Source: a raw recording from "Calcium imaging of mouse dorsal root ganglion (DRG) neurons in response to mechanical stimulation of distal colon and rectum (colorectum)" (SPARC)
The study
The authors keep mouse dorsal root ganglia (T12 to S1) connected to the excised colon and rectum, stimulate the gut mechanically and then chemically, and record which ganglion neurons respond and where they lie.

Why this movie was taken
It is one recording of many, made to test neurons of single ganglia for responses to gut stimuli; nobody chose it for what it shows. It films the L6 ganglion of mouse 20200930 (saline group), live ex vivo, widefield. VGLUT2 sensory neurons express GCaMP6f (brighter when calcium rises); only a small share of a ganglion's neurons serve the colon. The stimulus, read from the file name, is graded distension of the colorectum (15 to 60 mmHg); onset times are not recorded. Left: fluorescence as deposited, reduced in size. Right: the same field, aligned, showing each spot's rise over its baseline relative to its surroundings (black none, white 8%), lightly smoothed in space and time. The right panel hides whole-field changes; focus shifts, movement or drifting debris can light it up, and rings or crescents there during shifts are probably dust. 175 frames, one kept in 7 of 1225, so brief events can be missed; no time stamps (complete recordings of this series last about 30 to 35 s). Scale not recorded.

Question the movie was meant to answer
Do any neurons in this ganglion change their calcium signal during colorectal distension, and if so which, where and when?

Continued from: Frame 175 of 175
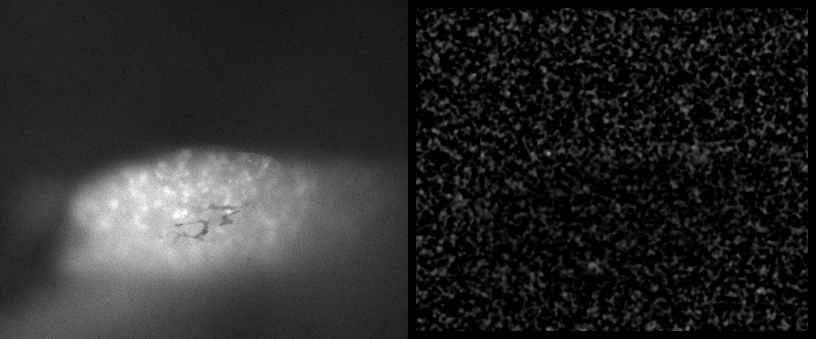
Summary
Colorectal afferents turn gut stretch into spikes, which travel to their somata in the L6 ganglion. There, calcium entry brightens GCaMP6f. Times assume 0.2 s per frame (35 s in total).

The ganglion is pulled from rest four times in the same direction, each time further: frames 7 to 32, 40 to 65, 73 to 98 and 105 to 130. Each hold lasts about 25 frames (5 s) with pauses of about 8. Feng-laboratory experiments used 5 s steps of 15, 30, 45 and 60 mmHg (PMC6513768), so the pulls very probably report the four distension steps through the nerve.

No soma rose clearly during the first two. In the third, one soma between the dark strands and the upper shoulder brightened from about frame 76, reached 3 to 5% above its surroundings, and faded over about a second after release. In the fourth it rose to about 6% (frames 111 to 116), rose again less strongly near 122, then waned while the pull was still held and stayed dark afterwards. The fourth pull also tilted or refocused the tissue, lighting borders, strands and flank together. A compact flank patch stayed at a steady, lower level to the end, probably a lasting shape or focus change.

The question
Largely answered. One neuron, the soma between the dark strands and upper shoulder, changed its calcium during the third and fourth pulls (frames 76 to 104 and about 108 to 129) and not during the first two or the final rest. Its delay, fluctuation during a steady hold, gradual decay and larger second response separate it from movement and dust. If the pulls are 15, 30, 45 and 60 mmHg in order, its threshold lies between 30 and 45 mmHg, as in a high-threshold afferent. No other soma was convincing; the patches at frame 109 look like movement or focus.

Pressure was not recorded, so its timing is inferred from the movement. Weak, deep, brief or ganglion-wide responses could have been missed, especially in the fourth step.

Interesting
1. The ganglion's own movement seems to keep the missing stimulus record. Two other recordings of this ganglion show the same four pulls at the same frames and a third shows most of the edges, while a mucosal-shear recording of another L6 ganglion lacks the pattern. I am fairly sure of this. Test: synchronise pressure with imaging.

2. The neuron stayed raised through the third step but lost most of its signal before the fourth ended. This could be faster adaptation at higher pressure or a gut that relaxes around the fluid; I am unsure which. Test: record gut volume and every frame of the trace, and repeat each pressure in random order.

3. The pull itself might excite axons, and it grows with pressure just as the response does. A gut origin is likelier because only one soma responds, but the movie cannot separate the two. Test: immobilise the nerve, or tug it without distension.

